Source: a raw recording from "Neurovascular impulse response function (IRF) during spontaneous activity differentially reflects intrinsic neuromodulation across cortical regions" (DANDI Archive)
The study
The authors use widefield imaging of the dorsal cortex in awake, head-fixed mice to ask whether the coupling between spontaneous neuronal activity and haemodynamics depends on neuromodulators such as norepinephrine and acetylcholine. Pupil, whisking and body movement track arousal.

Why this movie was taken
It is one of the control recordings with a mutant GRAB-NE sensor designed not to respond to norepinephrine, in a female C57BL/6 mouse at rest without a stimulus. Left panel: mutant sensor fluorescence, corrected for haemoglobin absorption (vessel artefacts can remain), -3.0 to +4.0% dF/F. Right panel: the same field as total haemoglobin (blood volume, from reflectance), -3.9 to +5.2 uM. Calcium is not shown. Both hemispheres, anterior up (possibly rotated or mirrored); black is outside the exposed cortex. Grey levels show change from each pixel's clip median, so steady brightness is removed. The 54 s excerpt of a 10 Hz recording has 181 frames, 0.3 s apart; every second one is interpolated. Smoothed; no motion or bleaching correction in making the clip; single cells not resolved; spatial scale not recorded. Body movement is highest at 40-44 s; pupil diameter is largest at 44-46 s.

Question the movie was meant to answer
Do the mutant sensor signal and blood volume change during spontaneous behaviour, and if so, when, where and how are they related?

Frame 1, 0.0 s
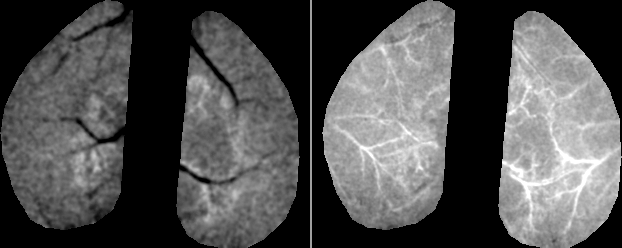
The dorsal cortex of both hemispheres is seen here with its surface blood supply. Pial arteries branch across the cortex and dive in to feed capillaries, and veins drain it. Arterial smooth muscle sets vessel calibre in response to local neurons, astrocytes and neuromodulators. Norepinephrine comes from locus coeruleus axons, which fire more with arousal and, in other work, can constrict cortical vessels. The mutant GRAB-NE sensor should not respond to norepinephrine, so the recording tests how much apparent sensor signal arises from blood, movement or other non-ligand effects as the resting mouse changes state.

At this moment the cortex holds somewhat more blood than its median for the clip. Total haemoglobin is raised most along branching surface vessels in both hemispheres, and more mildly in the tissue between them. The trees entering from the lateral edge are probably dilated middle cerebral artery branches, though a single frame cannot show whether they are widening or relaxing. Mutant sensor fluorescence lies near its median across most tissue, slightly higher in medial patches. It falls sharply along a few large vessels reaching the midline, probably veins, where haemoglobin correction is least reliable; that is poor evidence for local norepinephrine.

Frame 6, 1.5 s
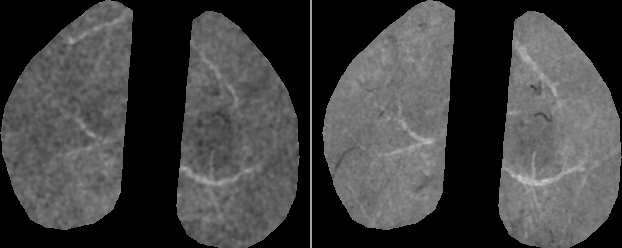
The pial arteries are giving up their extra blood, probably because their smooth muscle is constricting again after a dilation. Total haemoglobin falls quickly along the lateral branching trees of both hemispheres and more mildly in the tissue between them. By 1.5 s a few thin winding segments, in the medial cortex of one hemisphere and the lateral cortex of the other, hold less blood than their clip median. The large vessels reaching the midline stay raised, and the anterior one stands out more than at the start. Slower emptying downstream of arteries fits their being veins and supports the earlier identification.

Mutant sensor fluorescence along these same vessels flips from well below to slightly above its median, probably through incomplete haemoglobin correction as venous oxygenation or volume shifts. Tissue dims by about 1.2% throughout both hemispheres at 0.6 s and is back at its starting level by 1.2 s. Blood is falling during this dip, so residual absorption would have brightened the tissue. A brief movement, or a heartbeat or breath caught by a single sample, could contribute, and none of these requires norepinephrine.

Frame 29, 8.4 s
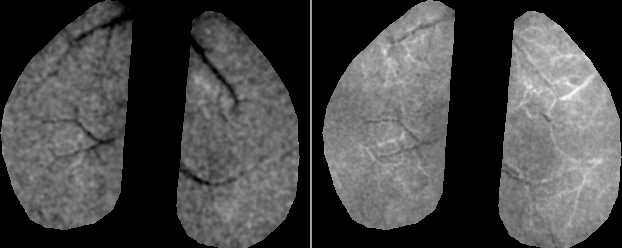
The cortex's pial arteries refill in surges, probably because smooth muscle relaxes, briefly constricts and relaxes again. A local surge comes first: posterior-medial branches and tissue in both hemispheres hold about 1.5 uM more blood than their median at 2.4 s, while lateral tissue stays near its own. By 3.0 s it has gone and thin branches in both hemispheres are depleted. Volume rises by 6.0 s, falls across both hemispheres at 7.2 s, then rebounds by 8.4 s, most strongly in the anterolateral branches of one hemisphere. The regional timing suggests local control on top of a shared drive; calcium is not shown, so the trigger is unknown.

The midline veins now read low for both haemoglobin and sensor while the arteries fill. Arterial inflow probably makes venous blood more oxygenated, disturbing both estimates, so the slow venous emptying I inferred at 1.5 s may be partly an oxygenation error.

Mutant sensor fluorescence rises with blood in the posterior-medial surge and later in some medial patches. Its broad dip of about 1% begins at 6.6 s, before the blood trough, and lasts through it. Simple residual absorption would not do this, so overcorrection or movement is likelier; norepinephrine is not needed.

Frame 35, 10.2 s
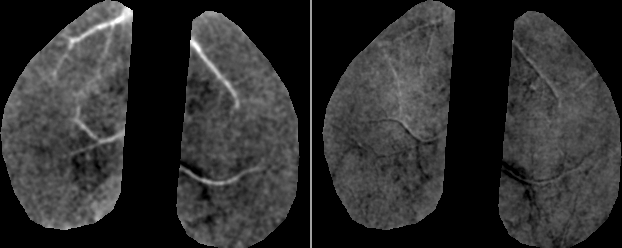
Pial arteries in both hemispheres complete their refill and then empty, probably as shared relaxation of arterial smooth muscle gives way to constriction. Their trees and the surrounding tissue hold most blood at 9.0 s; by 10.2 s most cortex is below its median, lowest posteriorly. That is fast for vasomotion, so a blood-pressure swing or movement could contribute.

The midline veins hold on to haemoglobin longer and stand out as the arteries fade, consistent with drainage following inflow. Mutant sensor fluorescence along them flips from low to high between 9.0 and 9.6 s, just after the fullest arterial inflow. My 8.4 s explanation was therefore too simple: venous oxygenation probably lags volume, and its sign is unresolved.

The mutant sensor also brightens in a roughly mirrored medial arc, clearest near 9.0 s and gone by 10.2 s, when posterior-medial tissue turns dim. In one hemisphere it partly follows a filled artery. Overcorrection, or activity-linked autofluorescence or pH, could produce this without norepinephrine.

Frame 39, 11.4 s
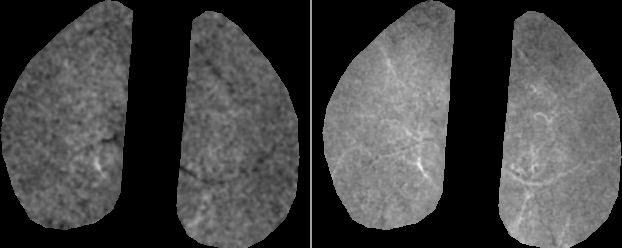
Blood returns to the cortex, probably as arterial smooth muscle relaxes again and inflow rises. The fine posterior-medial branches that were among the emptiest at 10.2 s refill conspicuously: a Y-shaped vessel stands out in one hemisphere by 10.8 s, and its counterparts in the other by 11.4 s. Tissue between them also gains blood, while the most anterior cortex lags. Local arteriolar dilation on top of a shared drive would fit. The refill so soon after emptying strengthens the case for a pressure or breathing contribution, and real samples 0.6 s apart could alias breathing.

Mutant sensor fluorescence rises across tissue by 10.8 s, then falls as blood keeps rising. Overcorrection, which I favoured at 8.4 s, cannot alone explain this; residual absorption, autofluorescence or movement may contribute. Along the Y-shaped vessel, however, sensor and blood rise together, pointing to local miscorrection. The midline veins' sensor signal flips from high to low, again more consistent with changing venous oxygenation or volume than with norepinephrine.

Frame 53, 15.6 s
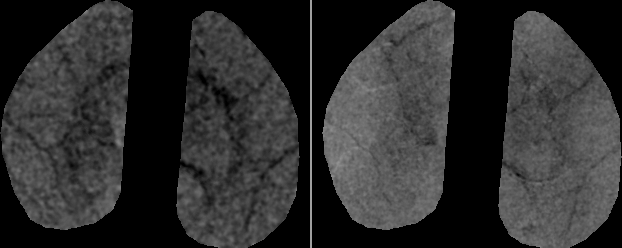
The medial cortex of both hemispheres loses blood while lateral cortex is largely spared, probably because medial arterioles constrict. Total haemoglobin first falls broadly from its 11.4 s peak, lingering medially at 12.0 s, partly recovers near 13.5 s and dips everywhere at 14.4 s. The medial deficit then appears at 15.0 s and persists at 15.6 s, while lateral tissue in one hemisphere returns to its median. A uniform pressure swing would not do this, so the pressure or breathing explanation I favoured at 11.4 s cannot account for this phase alone. Reduced local activity could drive it; so could the mouse's own norepinephrine, which still acts on vessels although the mutant sensor should not report it.

Mutant sensor fluorescence dims by about 1% across both hemispheres between 15.0 and 15.6 s, and somewhat more in the medial tissue that has lost blood. Low blood should instead brighten it, which again argues against simple residual absorption. The midline veins' sensor signal stands above neighbouring tissue at 12.6 s and weakly at 14.4 s, with haemoglobin near the tissue level; by 15.6 s it matches the tissue, while branches far from the midline darken more. Changing oxygenation or volume, imperfectly corrected, probably contributes.

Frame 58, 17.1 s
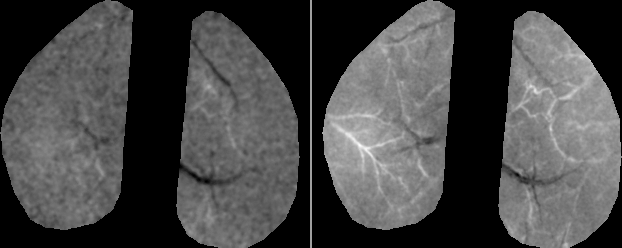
Pial arteries in both hemispheres dilate again, probably starting from a local demand in lateral cortex. The medial deficit persists to 16.2 s, while lateral tissue in one hemisphere is already gaining blood around a still inconspicuous arterial tree. That tree then fills strongly by 16.8 s. Tissue leading its feeding artery would fit dilation conducted upstream through vessel walls, as described in other work, but the sampling is too coarse to prove it. In the other hemisphere, a looping medial network, probably arterial anastomoses, is depleted at 16.2 s and overfilled by 17.1 s, so the medial constriction was brief.

A medial arc of low mutant sensor signal fades as this inflow begins. Tissue fluorescence brightens by 16.8 s, then falls while blood keeps rising, as around 11 s; no fixed correction error explains both phases. The midline veins' sensor signal darkens by 16.2 s, before the arteries visibly fill, weakening my suggestion at 8.4 s that fresh inflow causes it.

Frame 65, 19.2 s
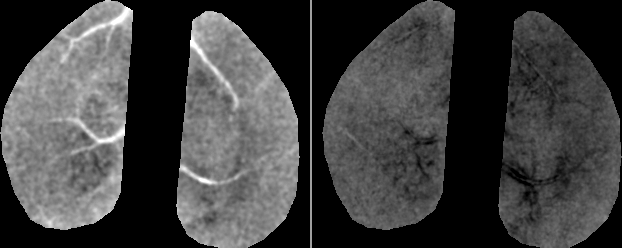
Pial arteries in both hemispheres finish filling and then empty together, probably as arterial smooth muscle constricts. Filling spreads to posterior-medial branches and surrounding tissue by 18.0 s. By 19.2 s most cortex is below its median, lowest posterior-medially in one hemisphere and medially and anteriorly in the other, leaving only a trace in one lateral tree. Such fast, bilateral emptying again allows a pressure contribution.

Mutant sensor fluorescence rises in mirrored medial arcs by 18.0 s, near peak volume, repeating the sequence around 9 s. One arc follows no conspicuous artery and is still present at 18.6 s as the arteries fade, making vessel miscorrection alone less likely; activity-linked autofluorescence or pH would fit. As blood leaves, fluorescence then brightens everywhere by 19.2 s, most in lateral and anterior tissue, as residual absorption would predict, so the arcs lose their contrast. Different processes probably dominate in different regions and phases.

The midline veins' sensor signal again turns high after peak filling, supporting delayed venous oxygenation changes. Their haemoglobin is mostly low as arteries empty, so the late drainage I inferred at 10.2 s does not recur; paired dark edges suggest calibre change or slight movement.

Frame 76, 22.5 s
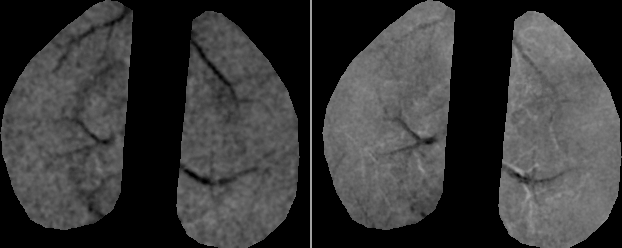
Cortical blood volume reaches a trough and then recovers more gradually, probably as arterial smooth muscle relaxes. Total haemoglobin falls further by 19.8 s, mainly medially. Posterior-medial branches refill first: the Y-shaped vessel fills briefly at 20.4 s while nearby medial tissue is still depleted, so a uniform pressure swing cannot explain this phase. Lateral tissue then regains blood by 21.6 s, as posterior-medial tissue empties again. Medial tissue lags until 22.5 s, when fine posterior-medial arteries, clearest in one hemisphere, fill beside still-depleted midline veins.

The midline veins lose haemoglobin by 19.8 s while their sensor signal is still high or fading; it turns low from 21.0 s and deepens. Venous volume alone therefore does not set the sensor artefact; lagging oxygenation remains likelier.

Mirrored medial arcs of mutant sensor signal, bright near 18.0 s, are now dim around 21.0–21.9 s, following the blood trough. That fits activity-linked autofluorescence, pH or regional miscorrection. Wider tissue dims by almost 1% between 21.0 and 22.2 s, before much blood has returned, so residual absorption explains at most part of it.

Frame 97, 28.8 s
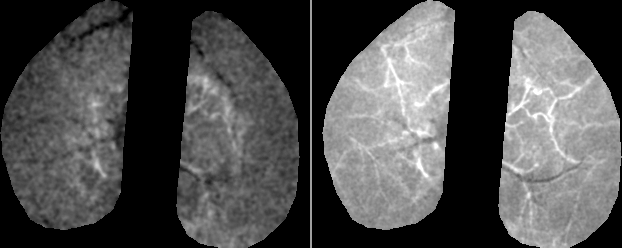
The cortex's pial arteries pass through a moderate refill and a deep medial constriction to strong dilation, probably through a shared smooth-muscle drive with local modulation. Blood rises across both hemispheres to about 1.5 uM above its median at 23.4 s, falls by 24.6 s and recovers at 25.8 s, mostly outside medial cortex. Two short winding segments of the looping medial artery are depleted on their own at 23.4–25.2 s, so smooth muscle probably constricts there locally. Medial cortex and its arteries then lose most blood at 27.6 s, with anterior and lateral tissue relatively spared. By 28.8 s arterial trees stand out in both hemispheres. A swing this fast could include blood pressure, but the regional trough argues against pressure alone.

Mutant sensor fluorescence dims by about 1% everywhere at 24.0–25.2 s as blood drains, the opposite of residual absorption. It dims again in mirrored medial zones at the trough and brightens there with refilling. The stronger arc partly overlies filled medial arteries, yet equally conspicuous anterior and lateral arteries show no matching rise; regional miscorrection, activity-linked autofluorescence or pH remain possible without norepinephrine.

The midline veins' sensor signal turns mostly high near 24.0 s and clearly high by 27.0 s, each time as blood drains, again fitting delayed oxygenation. The anterior veins are dark at 28.8 s.

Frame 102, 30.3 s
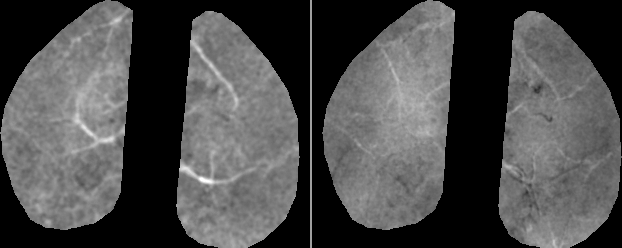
Cortical arteries finish filling and then rapidly lose blood, probably as dilated arterial smooth muscle constricts again. Between 28.8 and 29.4 s, blood increases in tissue, especially medially, and along the midline veins, after the arterial trees are already full, consistent with inflow passing through capillaries into drainage. By 30.0 s much of this blood has gone. The two winding segments of the looping medial network are now depleted again, while lateral branches and anterior-medial tissue in the other hemisphere retain some; this uneven emptying suggests local constriction on top of any pressure fall.

Mutant sensor fluorescence forms mirrored medial arcs by 29.4 s, near peak blood volume. They extend beyond the conspicuous arteries, so the partial overlap noted at 28.8 s does not explain them; activity-linked autofluorescence, pH or regional miscorrection remains possible. At 30.0 s medial fluorescence is still high although much blood has left, and the arcs lose contrast partly because lateral tissue brightens, as residual absorption would predict there. The posterior veins' sensor signal is bright by 29.4 s and that of all midline veins by 30.0 s, staying high as their haemoglobin falls. Delayed oxygenation fits.

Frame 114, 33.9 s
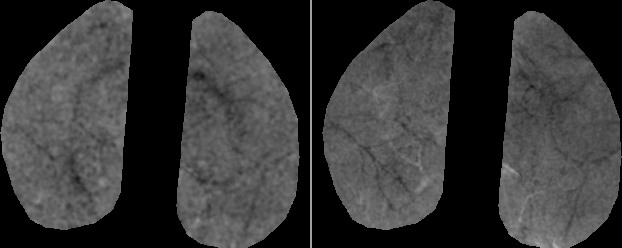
Pial arteries constrict in two steps around a brief, weak refill, and the cortex ends in another blood trough. Tissue volume falls by 30.9 s, then posterior-medial and lateral branches fill at 31.5 s and surrounding tissue gains blood by 32.1 s. The lateral tree of one hemisphere then empties by 32.7 s, and by 33.9 s trees in both hemispheres are depleted, as is anterior-medial tissue. Meanwhile the Y-shaped vessel and a posterior branch in the other hemisphere begin refilling, so a pressure fall alone is insufficient; posterior arterioles probably relax first, as around 20.4 s.

Mutant sensor fluorescence rises broadly with tissue blood at 32.1 s and dims medially as it drains, which simple residual absorption would not predict. At 33.9 s it also darkens along the depleted lateral tree, pointing to overcorrection there, while the medial dimming is wider. The veins' sensor signal brightens at 32.7 s, just after even this weak refill, then turns dark, again fitting delayed oxygenation. None of this needs norepinephrine.

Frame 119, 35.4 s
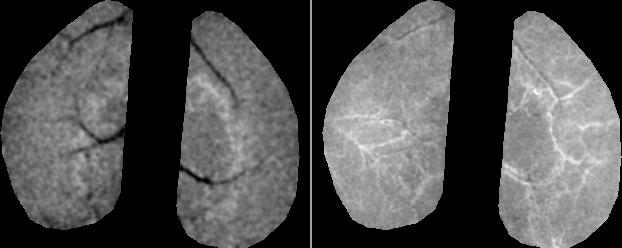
Pial arteries in both hemispheres refill strongly from the trough, probably as arterial smooth muscle relaxes together. Lateral tissue gains blood by 34.8 s, before its arteries stand out at 35.4 s, repeating the order near 16–17 s and again compatible with upstream-conducted dilation, which has been described along pial arteries of awake mice (PMC7481125), though one sample cannot prove it. By 35.4 s the looping medial network and lateral trees are full, but the medial tissue inside the loop lags, so inflow remains regionally controlled. The posterior head start I noted at 33.9 s did not build: the Y-shaped vessel fades before the main refill.

The midline veins turn sharply low in mutant sensor signal by 34.8 s, before arterial filling. They probably carry oxygen-poor blood left from the low-flow trough, rather than the fresh arterial blood I proposed at 8.4 s.

Medial sensor arcs switch from dim to bright by 35.4 s. The stronger arc partly follows the filled artery but is wider, leaving regional miscorrection and activity-linked autofluorescence or pH possible.

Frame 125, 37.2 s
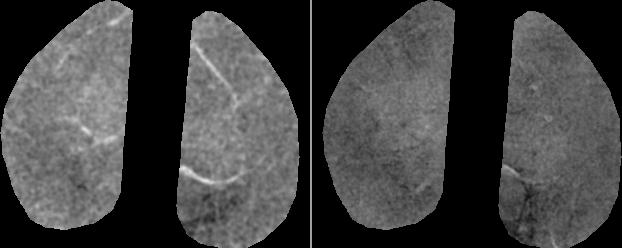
Pial arteries reach peak filling and then the whole cortex drains, probably as arterial smooth muscle constricts. The medial tissue inside the loop, late at 35.4 s, catches up by 36.0 s as the posterior midline vein fills most strongly, consistent with arterial inflow passing through capillaries into drainage. Most of the added blood is gone by 36.6 s, fast for smooth muscle alone, so a pressure fall or movement may contribute. Local constriction probably takes over: by 37.2 s posterior-medial branches and lateral tissue in the opposite hemisphere are most depleted, while medial tissue there and the posterior vein retain blood.

The veins' mutant sensor signal flips to high by 36.0–36.3 s, peaks around 36.6 s and then fades, again fitting delayed oxygenation. Mirrored medial arcs peak with blood at 35.7–36.0 s and fade as it drains. Posterior-medial sensor dims with local blood, as overcorrection predicts, but tissue elsewhere brightens after 36.6 s while blood keeps falling, fitting residual absorption. The contamination is therefore regional, and norepinephrine is not needed.

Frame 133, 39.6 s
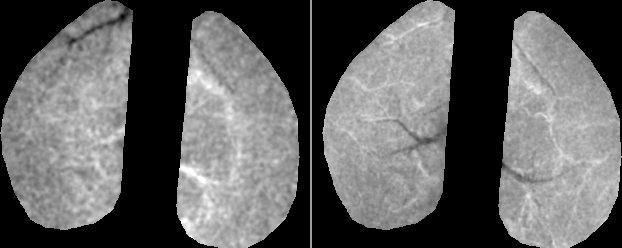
Pial arteries stay constricted through a patchy trough and then fill strongly together just before the mouse's main body movement at 40–44 s. Blood partly recovers at 37.8 s, mainly in medial tissue of one hemisphere, while posterior branches in the other stay depleted. It falls again by 39.0 s. By 39.6 s tissue, the looping medial network and lateral trees have all refilled, tissue by almost 3 uM in 0.6 s. A shared relaxation of arterial smooth muscle probably contributes, but this is fast for vasomotion alone, so a pressure rise or movement may add to it.

At 39.0 s veins show paired light and dark edges in both measurements, so the brain has probably shifted slightly; muscle tensing before the main movement could do this.

Mutant sensor fluorescence falls from 37.8 to 39.0 s and then jumps by 1.3–1.8% across both hemispheres at 39.6 s, strongest in mirrored medial arcs and posterior-medial tissue. It rises together with blood, which simple residual absorption would not predict; movement or miscorrection could contribute without norepinephrine. By 39.6 s the anterior veins read low but the posterior veins high for sensor, so my 35.4 s explanation of oxygen-poor venous blood cannot cover all veins; displacement probably contributes.

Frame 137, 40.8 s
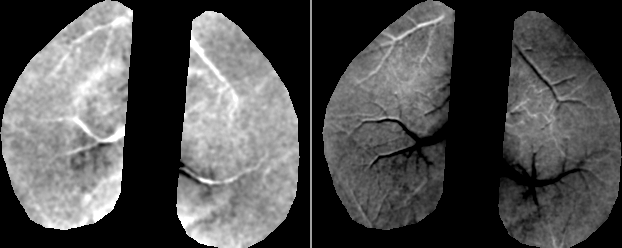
As the mouse begins its main movement, blood drains abruptly from the midline veins, probably because a shift of the brain or a rise in intracranial pressure squeezes these soft, low-pressure vessels. Medial tissue and the looping arteries first finish filling, and the posterior veins lose their deficit, with the one opposite the Y-shaped vessel slightly raised by 40.2 s. Within the next 0.6 s total haemoglobin collapses along the posterior veins and their tributaries, and falls in surrounding posterior tissue and across much of one hemisphere. That is too fast for arteriolar constriction, and parts of the arterial loop stay full. An early haemoglobin fall in large draining veins at locomotion onset has been reported in other mice (PMC11931294). Paired edges along many vessels show displacement as well. The anterior vein of the other hemisphere stays raised, so the effect is regional.

Mutant sensor fluorescence drops back to its median at 40.2 s although blood has not changed, then brightens by almost 2% in every region at 40.8 s as blood falls. Residual absorption could contribute to the second step but not the first; movement probably adds to both. This rise at movement onset could pass for norepinephrine release, yet the mutant should not report it.

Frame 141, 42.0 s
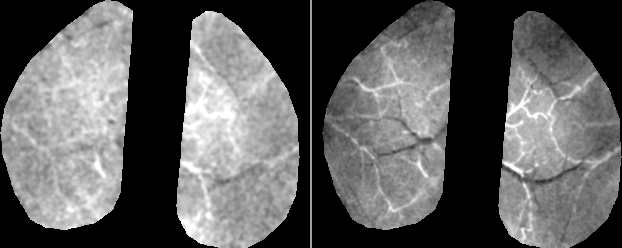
Pial arteries dilate strongly in both hemispheres as the mouse keeps moving, probably because neural activity and arousal relax arterial smooth muscle. The looping medial network is already refilling at 41.4 s. By 42.0 s it, the lateral trees, the Y-shaped vessel and posterior branches opposite all hold well above their median blood, and medial tissue is about 2 uM above its own. The most anterior cortex stays below its median, so pressure or displacement alone is insufficient. In other work, locomotion likewise raises blood volume in limb somatosensory cortex but little or not at all in frontal cortex (PMC6893036).

The posterior midline veins recover only part of their deficit by 42.0 s, while their tributaries largely fade into tissue. This quick partial reversal fits transient compression or displacement at movement onset.

Mutant sensor fluorescence stays almost 2% above its median across both hemispheres while blood swings from about 1 uM below to nearly 1 uM above, so residual absorption cannot account for the sustained rise. It is strongest along the filled loop, its surrounding medial tissue and the Y-shaped vessel, but along the recovering veins it falls back to or below the tissue level. Movement, autofluorescence or pH could sustain it without norepinephrine.

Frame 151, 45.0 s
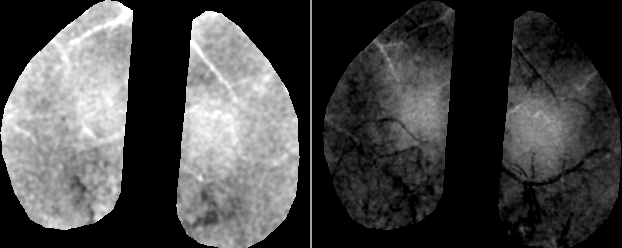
Blood first concentrates in medial cortex of both hemispheres, probably through activity-driven dilation, and then drops almost everywhere as movement ends. An anterior-medial artery fills from 42.6 s, and tissue around it peaks at 43.2 s, at least 5 uM above its median in one hemisphere. This medial zone probably includes active limb sensorimotor cortex. Posterior branches, including the Y-shaped vessel, fade first. Between 44.4 and 45.0 s most cortex falls by about 2 uM to far below its median, while paired medial patches are relatively spared. A drop this fast points to a pressure fall or displacement more than to arterioles alone, although constriction, including by the mouse's own norepinephrine, could contribute while the pupil is near its largest. Local dilation probably protects the medial patches.

The posterior veins' deficit deepens again at 42.6 s with paired edges, so the recovery I noted at 42.0 s was interrupted by renewed displacement.

Mutant sensor fluorescence stays about 2% above its median across both hemispheres through 45.0 s, peaking near 42.6 s, whether blood is above or below its median. Medial patches reach over 3%; posterior-medial tissue falls back furthest, with its blood. A sustained, arousal-timed rise thus occurs in a sensor designed not to bind norepinephrine; movement, miscorrection, autofluorescence or pH could produce it.

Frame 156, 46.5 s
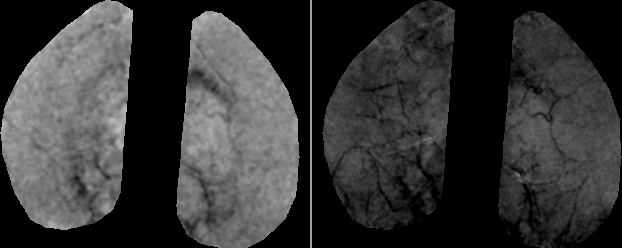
Constriction now reaches the medial arteries, probably because the local dilation that protected paired medial cortex during movement has faded. By 46.5 s that tissue has lost its relative excess of blood, and the looping medial network and fine branches in both hemispheres fall below their median, clearest from 46.2 s. Lateral and anterior tissue regains some blood but stays well below its median, and a long posterior vein goes from depleted to slightly full, leaving paired edges near the midline. Part of the 45.0 s deficit was therefore probably venous displacement, while the lasting remainder fits arteriolar constriction.

Mutant sensor fluorescence loses its movement-related elevation, halving to about 1% at 45.6 s and 0.8% at 46.2 s as body movement subsides, although the pupil is still near its largest. Returning blood could explain the first step laterally, as residual absorption predicts, but blood then falls again while the signal keeps dropping. Medially, a dark arc deepens beside the emptying arterial loop, with a fainter counterpart opposite, fitting overcorrection but extending wider than the artery. The anterior veins' brightness fades too, probably with changing venous oxygenation; none of this requires norepinephrine binding.

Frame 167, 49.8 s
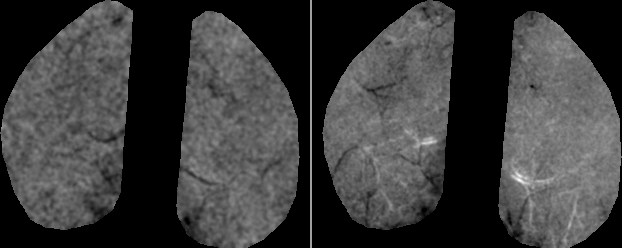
The cortex recovers from its post-movement blood trough in steps, probably as constricted arterioles relax. Blood recovers partly at 47.4 s, slips back by 48.0–48.6 s, mostly in one hemisphere, and then returns. The looping medial arteries lose their deficit over about 2 s, although the branch running laterally from the loop stays depleted through 48.6 s. By 49.2 s tissue is refilling, and by 49.8 s posterior branches fill in both hemispheres. An anterolateral tree and a posterolateral artery in one hemisphere remain depleted, so relaxation is uneven. The posterior midline veins regain blood with paired edges still present, so some displacement probably outlasts the movement.

The midline veins turn low in mutant sensor fluorescence at 47.4 s and sharply low at 48.6–49.2 s, before most arterial filling, then fade towards the tissue level. This again fits oxygen-poor blood left by low flow, as at 35.4 s. The medial dark arcs disappear as blood returns. Tissue sensor signal stays about 0.5–0.9% above its median as refilling starts, then falls broadly below it by 49.8 s; residual absorption explains only the later phase, and norepinephrine binding is not needed.

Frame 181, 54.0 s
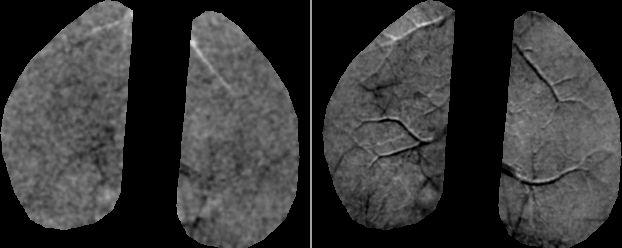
Blood returns to the tissue and veins while a medial artery constricts locally, probably because smooth muscle is controlled segment by segment. After a brief dip at 50.4 s, blood rises in tissue at 51.0–51.6 s, most in anterolateral cortex of one hemisphere, and veins fill with their tributaries. In that hemisphere a winding segment of the medial artery, already depleted at 49.8 s, is emptiest at 50.4–51.0 s. The next winding segment is depleted at 51.0–51.6 s, and thin depletion follows the rest of the loop and its lateral branch by 52.8 s before clearing by 53.4 s. The same two segments emptied together near 1.2 s, 24 s and 30 s, the first tending to lead. That slow, vessel-bound sequence fits constriction better than pressure. By 54.0 s paired edges follow veins in both hemispheres, so the brain has probably shifted abruptly; this is not new venous filling.

Mutant sensor fluorescence darkens at the depleted segment, fitting overcorrection, but brightens broadly with blood by 51.6 s and fades with it by 53.4 s, which residual absorption would not predict. At 54.0 s the anterior veins turn high and medial patches dim. The mutant signal thus changes with blood, movement and region in varying ways, without norepinephrine binding being needed.

